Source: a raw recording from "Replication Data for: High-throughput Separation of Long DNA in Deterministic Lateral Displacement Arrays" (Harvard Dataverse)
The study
The authors pump purified, dye-stained DNA through PDMS micropillar arrays (deterministic lateral displacement, designed to shift larger objects sideways relative to the flow) and test how DNA length, concentration and flow speed affect its path. There are no cells or enzymes; transport is passive.

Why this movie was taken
It is one of many recordings, each at one pressure, made to measure where DNA sits across the channel at the inlet and outlet. Here phage lambda DNA (48.5 kbp) at 6 µg/mL, a dilute sample, is driven at a listed 20 mbar (about 330 µm/s mean in the gaps) in 5x TE with 3% beta-mercaptoethanol and Pluronic, 22 °C. The outlet region is shown; the sample was fed along one side beside DNA-free buffer. Flow is inferred to run bottom to top. Grey is widefield fluorescence of YOYO-stained DNA; pillars (pitch about 18 µm, gaps 2.8 µm, row shift 1/50) are unstained. 10x, 1.6 µm/pixel; 220 consecutive frames, 101.7 ms apart (exposure 100 ms), 48.84 to 71.12 s of a 120 s recording. Flow start time is unknown. Moving DNA is motion-blurred and apparent pattern motion may be aliased. Brightness is not comparable between movies.

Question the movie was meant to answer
How is the DNA distributed across the array near its outlet at this pressure and concentration, and is that distribution steady over time?

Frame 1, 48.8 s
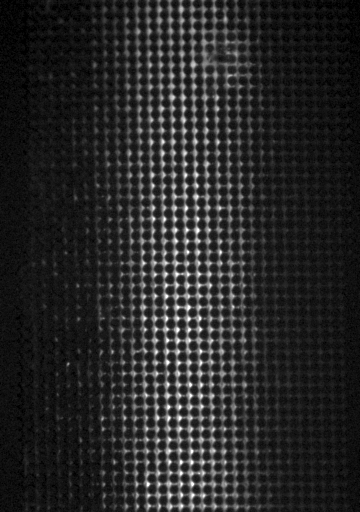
Lambda phage DNA molecules, each 48.5 kbp and far longer than a gap when stretched, are carried passively by pressure-driven buffer through a forest of pillars. At rest such a DNA is a loose coil about a micrometre across. A standard empirical estimate for rigid spheres puts this array's displacement threshold near 0.6 µm, so a relaxed coil could be bumped sideways at successive pillars, along the tilted lanes. Shear in the gaps can stretch and align the chain, however, making it effectively thinner and able to zigzag with the flow. At 6 µg/mL the coils are probably below overlap and should interact little. The recording tests where DNA ends up across the outlet, and whether that position holds.

DNA already occupies a broad band of roughly fifteen lanes. YOYO signal is strongest in the central lanes and where the gaps between pillars meet, and each 100 ms exposure blurs moving molecules into continuous streaks. The left flank thins into scattered bright spots, perhaps individual molecules or small clumps, while the right falls to a faint haze. A disturbed patch near the downstream end may be a pillar defect or trapped material. One frame cannot establish steadiness, nor displacement without the inlet profile.

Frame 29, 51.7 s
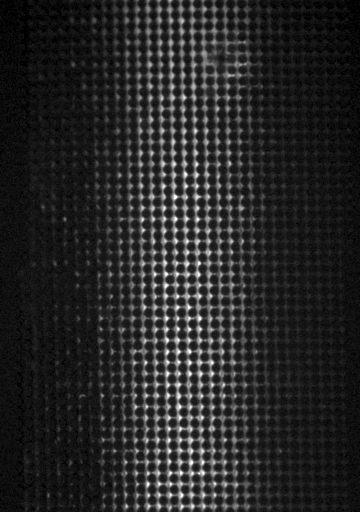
The outlet distribution holds steady over these 2.9 s, even though the DNA forming it is being replaced. DNA moves downstream in every part of the band, but not at one speed: on the left flank most travels at about 60 µm/s, or some ten rows over the interval, while from the band's centre rightward much of it travels at 100 to 120 µm/s, or 16 to 19 rows. My estimate from gap speed and pillar geometry, roughly 100 µm/s, fits the faster DNA. New molecules refill the same central lanes, with no visible widening or sideways drift, which suggests a balanced supply.

On the sparse left flank, discrete objects, probably molecules or small clumps, can be followed. The brightest advances about 12 rows at roughly 80 µm/s without leaving its tilted lane, too short a path to tell bumping from zigzagging.

The downstream patch stays put. YOYO signal appears over pillars there, which elsewhere are dark, so DNA probably slips past pillars that no longer seal the channel. A small bright bridge between lanes at the left edge of the band also recurs, perhaps DNA held in the slow lateral gap or snagged on a pillar.

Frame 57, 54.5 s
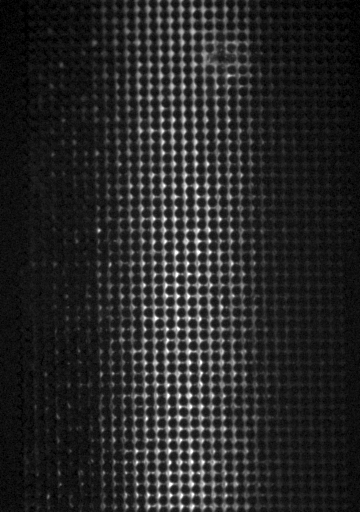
The outlet band stays steady for another 2.8 s. New DNA keeps refilling the same central lanes, and neither edge moves beyond its normal flicker. The listed concentration helps explain this. At 6 µg/mL I estimate about 0.1 lambda molecule per cubic micrometre, or some 16 per pillar cell for each micrometre of channel depth if the feed arrives undiluted. The centre therefore averages many coils even though they barely touch, while the sparse left flank still fluctuates as single objects arrive, such as the bright spot now just outside the band.

The two flanks differ: bright, discrete objects on the left, mostly moving at about 60 µm/s, and a dim haze on the right. In the lanes just beyond the right edge, faint fluctuations travel downstream at about 110 to 120 µm/s, independently in each lane, so at least that part of the haze is moving DNA, not light scattered from the band. The lanes lean left going downstream, so the left objects could be larger clumps or coils bumped farther, and the haze shorter fragments. Both are guesses.

The bridge at the band's left edge drops to its neighbours' level near 53.6 s and is at its brightest by 54.2 s, so the DNA lighting it comes and goes. The downstream patch stays in place, with no sign that either obstruction is growing or diverting the band.

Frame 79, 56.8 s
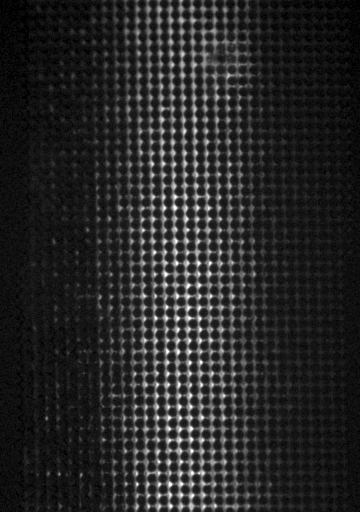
The outlet band is still steady, although its DNA is being exchanged at different rates across the array. Crossing these roughly 46 rows takes about 7 s at the 115 µm/s common from the band's centre rightward, so that fast DNA has been fully replaced since 48.8 s. At the 60 µm/s typical of the left flank it takes nearly 14 s, so only somewhat more than half of the slow DNA has been. Each new population settles into the same lanes, and neither edge has moved beyond its flicker.

Diffusion alone would do little here: a relaxed lambda coil, at about 0.5 µm²/s, would wander only some 3 µm in 8 s, well short of the 18 µm lane spacing. The row shift adds only about one lane over the view. Bumping and zigzagging would therefore leave very similar bands here, and most of any displacement must have happened upstream; following single objects along their lanes is the better test.

The bright spot beside the left edge moves on down its lane, one row by 54.9 s and two by about 55.4 s, slower than most of its neighbours. It is therefore a passing molecule or clump, not DNA snagged in place. The bridge flickers around its usual brightness, and the downstream patch remains fixed.

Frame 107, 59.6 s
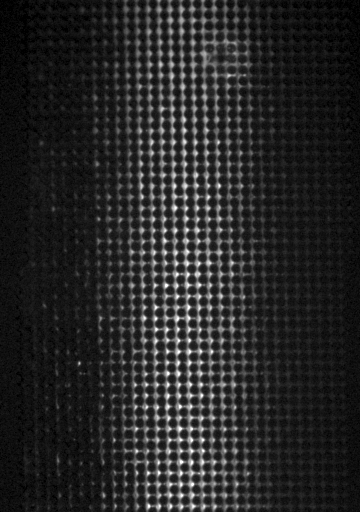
The outlet band holds steady for a further 2.8 s: inflowing DNA keeps replacing what leaves, and the central lanes and both flanks stay within their usual flicker.

The sparse left flank shows this transport directly. In one lane just outside the band, the brightest compact DNA object can be followed without a break from 57.0 to 59.6 s, advancing about nine rows at roughly 60 µm/s in the inferred flow direction. Several fainter objects nearer the channel's left side keep similar pace, mostly 55 to 80 µm/s. These are slower than my average estimate and than much of the DNA in the band's right half, as if larger coils or clumps were slowed near pillars. Staying in one lane doesn't yet reveal the mode, because a zigzagging coil has only about a one-in-six chance of changing lane over nine rows.

Within the band, YOYO-stained DNA also lights the lateral gaps, where flow should be slow, and these links vary without accumulating signal. The downstream patch stays fixed, its brighter outline within earlier variation, with specks of DNA over pillars that should exclude it.

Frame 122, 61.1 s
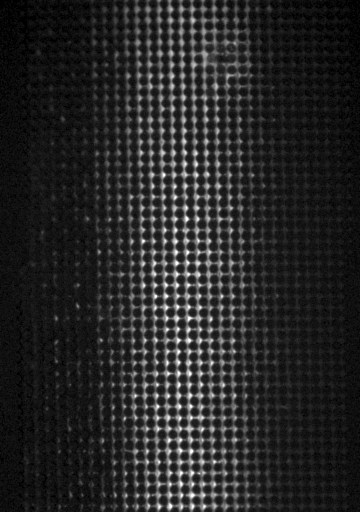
The outlet band remains steady, and the same individual DNA objects keep moving along the sparse left flank. The compact spot just outside the band moves downstream through every sampled moment, covering about five rows at roughly 65 µm/s. A second, nearer the channel's left side, covers six to seven rows at about 80 µm/s. Both support the inferred flow direction.

Each stays in its own tilted lane, though over this distance zigzagging need not produce a visible lane change. Their compact, persistent brightness suggests condensed coils or small clumps rather than strongly stretched chains, but exposure blur hides conformation. Both lag my rough average and the fastest DNA from the band's centre rightward, perhaps because they travel near pillars or the channel floor or roof.

The bridge brightens and fades again without accumulating DNA, and the downstream patch stays fixed.

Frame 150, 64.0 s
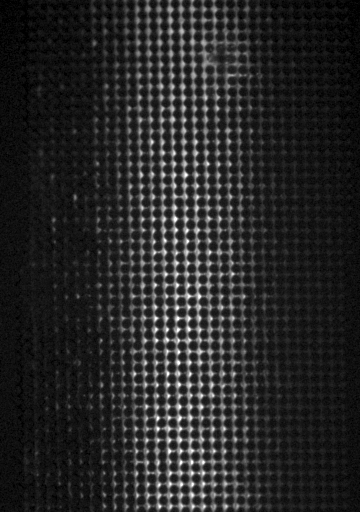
The outlet band remains steady while DNA continues through it, and three compact objects on the sparse left flank now give long tracks. Moving downstream throughout, two cover about 10 to 11 rows at 60 to 70 µm/s; the third, nearest the side of the channel, covers nearly 13 at about 80 µm/s. None arrests in a way that would suggest snagging. Their speed differences probably reflect different paths or depths within the channel.

All three have stayed in their tilted lanes since they came into view, some 20 to 35 rows each and more than 80 together. Zigzagging would predict about 1.7 lane crossings over that distance, so seeing none favours bumping for these bright objects, though three objects are few and say nothing of the dimmer DNA in the band.

At 60 to 80 µm/s, crossing the view takes about 10 to 14 s, so after 15 s even objects this slow should have been replaced, and the faster DNA farther right about twice. That makes the steadiness more convincing. The downstream patch remains fixed, without sustained growth.

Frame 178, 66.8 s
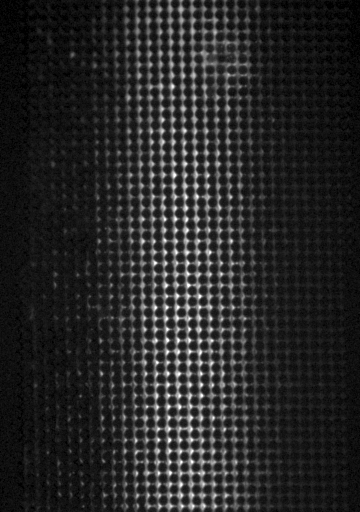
The outlet band stays steady for another 2.8 s while DNA keeps flowing through it: the central lanes remain strongest, and changes in the lateral gaps and at both edges come and go without accumulating YOYO signal.

On the sparse left flank, the bright DNA object in the lane just outside the band can be followed downstream through every sampled moment, covering about 13 rows at roughly 80 µm/s, faster than the 60 µm/s it kept before. Objects on this flank tend to quicken toward the downstream end, perhaps because the flow redistributes there. A fainter object two lanes nearer the channel's side starts slightly behind it, draws level at about 65.9 s and pulls ahead at 105 to 115 µm/s. Fast transport is therefore possible on this side too, so slow fluid alone doesn't explain why most flank objects lag. Neither stalls on a pillar.

The brighter object shifts sideways by about a quarter of a lane, just as the tilted lane does. That is what bumping predicts. A zigzagging coil has about a one-in-four chance of changing lane over 13 rows, but this object has now kept its lane for about 40 rows, which strengthens the case.

The downstream patch stays fixed without growing, and DNA still reaches the lanes beyond it.

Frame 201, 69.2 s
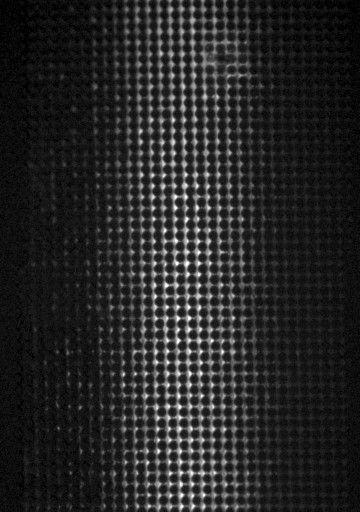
The outlet band remains steady: DNA still flows through the same central lanes and neither flank shifts beyond its flicker. The bright DNA object followed in the last notes keeps moving along its lane on the sparse left flank, covering about five rows at 80 to 90 µm/s, and then leaves the view by 68.0 s. It entered near 55.8 s, so it crossed nearly the whole view, about 46 rows in 12 s, without leaving one tilted lane. A zigzagging coil would have roughly a one-in-ten chance of doing that, so this object was very probably bumped along.

At the bridge inside the band's left edge, the lateral gap sits at its neighbours' level near 66.6 s, brightens by 68.0 s, peaks near 68.4 s, and remains bright more weakly at 69.2 s. A molecule carried at 80 µm/s would pass about five rows in that time, so the DNA was probably held briefly in slow fluid, or draped around the pillar just downstream. Hooking of long DNA is known from other post arrays, and a stretched lambda chain could reach between adjacent lanes. Successive molecules passing the same gap could look similar, and the same gap has flared and faded before, which points to something about the site. The band doesn't divert, and the downstream patch stays fixed.

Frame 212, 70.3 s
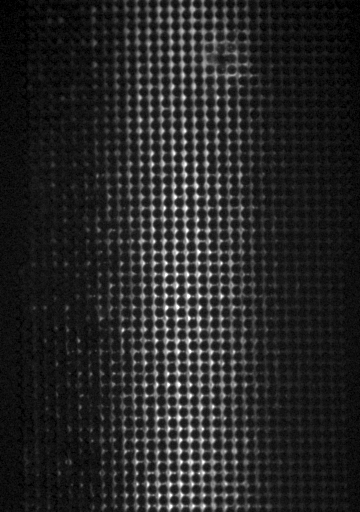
The outlet band remains steady for another 1.1 s: DNA still fills the same central lanes, and both flanks stay within their flicker. On the left flank, typical DNA would advance only about four rows in this time, and the faster DNA farther right about seven, so this adds little to the earlier evidence.

The DNA in the bridging lateral gap just inside the band's left edge is still distinct at 69.4 s, then fades by 69.8 to 70.3 s to about the gap's usual level, which is still brighter than the gaps above and below it. A stained lambda chain is only about 20 µm long, so a simple hook dragged off a pillar at 80 µm/s should clear in a few tenths of a second. A flare lasting well over a second, in a gap that is brighter than its neighbours most of the time, therefore favours a lasting feature of that site, such as slower fluid or a rough or sticky pillar that holds successive molecules, over one hooked chain. No lasting clog forms there, and the downstream patch stays fixed.

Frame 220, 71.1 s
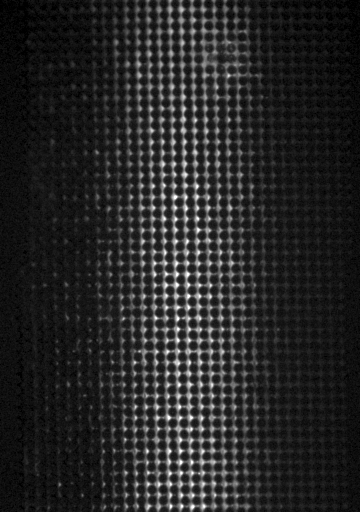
The outlet band ends this series as it began. DNA keeps flowing through the same central lanes, and over this last 0.8 s neither flank shifts beyond its flicker. The bridging lateral gap just inside the band's left edge brightens again, to nearly its strongest by 71.1 s, probably as more DNA passes or is briefly held, but the recording stops before showing whether it clears. The downstream patch is still fixed and has not spread.

Over the full 22 s, DNA at the left flank's usual 60 µm/s would have been replaced about one and a half times and DNA at 115 µm/s, common from the band's centre rightward, about three times. The band's centre still moved by no more than about a tenth of a lane, so the pattern reflects a sustained balance of supply and transport. That fits a dilute sample whose coils rarely interact.

The left-flank objects also bear on the mechanism. Across more than a thousand rows of their combined paths, they show no net drift between tilted lanes, where zigzagging would predict twenty or more crossings toward the right. These bright objects are therefore mostly bumped. The crowded band can't be resolved this way, so its mode, and its total displacement from the inlet, stay open.

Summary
Pressure-driven buffer carries YOYO-stained lambda DNA passively through tilted lanes between pillars. A resting coil, about a micrometre across, may be large enough to bump sideways at each pillar, while a chain stretched by shear could zigzag with the flow. From 48.8 to 71.1 s, DNA filled a band of about fifteen lanes, strongest at its centre, with scattered bright objects on the left flank and a faint haze on the right. All of it moved downstream, but at different speeds: mostly about 60 µm/s on the left flank, with 100 to 120 µm/s common from the band's centre rightward. DNA therefore crossed the view in roughly 7 to 14 s, and the band kept its place while its molecules were replaced about one and a half to three times. Left-flank objects kept to their tilted lanes; one stayed in a single lane for about 46 rows, from 55.8 to 68.0 s. One lateral gap inside the band's left edge was brighter than its neighbours most of the time and flared near 54.2, 68.4 and 71.1 s. A disturbed downstream patch stayed fixed without lasting growth or diverting the band.

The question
The movie answers most of this. At this pressure and concentration, DNA near the outlet is concentrated in a broad, roughly central band, not spread evenly across the array. That distribution is steady for 22 s: the band's centre moves by no more than about a tenth of a lane, and average brightness in each lane varies by only a few percent. Slower changes elsewhere in the 120 s recording remain untested. YOYO brightness gives relative position rather than molecule counts, especially if illumination is uneven. The bright left-flank objects mostly bump: over more than a thousand combined rows they show no net lane changes, where zigzagging would predict twenty or more. The mode of the crowded band and the total displacement stay open, because its molecules can't be followed singly and the inlet profile is missing. In another recording of the same dilute DNA at 500 mbar, the outlet band is narrower and lies eight or nine lanes farther right. If the sample enters on the right, from which the lanes lean away, DNA is displaced more at 20 mbar.

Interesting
First, the flanks carry DNA that behaves differently: bright, mostly slow objects on the left, where the lanes lean, and dim, faster signal on the right. The haze just beyond the band fluctuates independently in each lane while moving at about 115 µm/s, so it is moving DNA, not scattered light. Clumps or large coils may be displaced farther and slowed near pillars, and fragments less. The contrast is clear, but the size explanation is a guess. Sizing DNA collected from each flank, or imaging both at higher magnification with short exposures, would test it.

Second, one lateral gap inside the left edge is among the most persistently bright in the array, yet repeatedly flares and fades. It may catch and release DNA through a rough or sticky pillar, slow fluid or hooking. I'm confident of the recurrence, not the cause. Single-molecule imaging there, with tracer beads and different surface coatings, could separate these.

Third, YOYO signal lies over the pillars in the downstream patch, where they should exclude DNA, and bright lateral links recur around it. A patch sits at the same place in the array in the 500 mbar recording and in one of concentrated DNA, so it is probably a feature of the device, such as pillars parted from the lid around lodged debris, not a clog made by this sample. I'm confident it is fixed, less so about the parting. Brightfield imaging would test it.

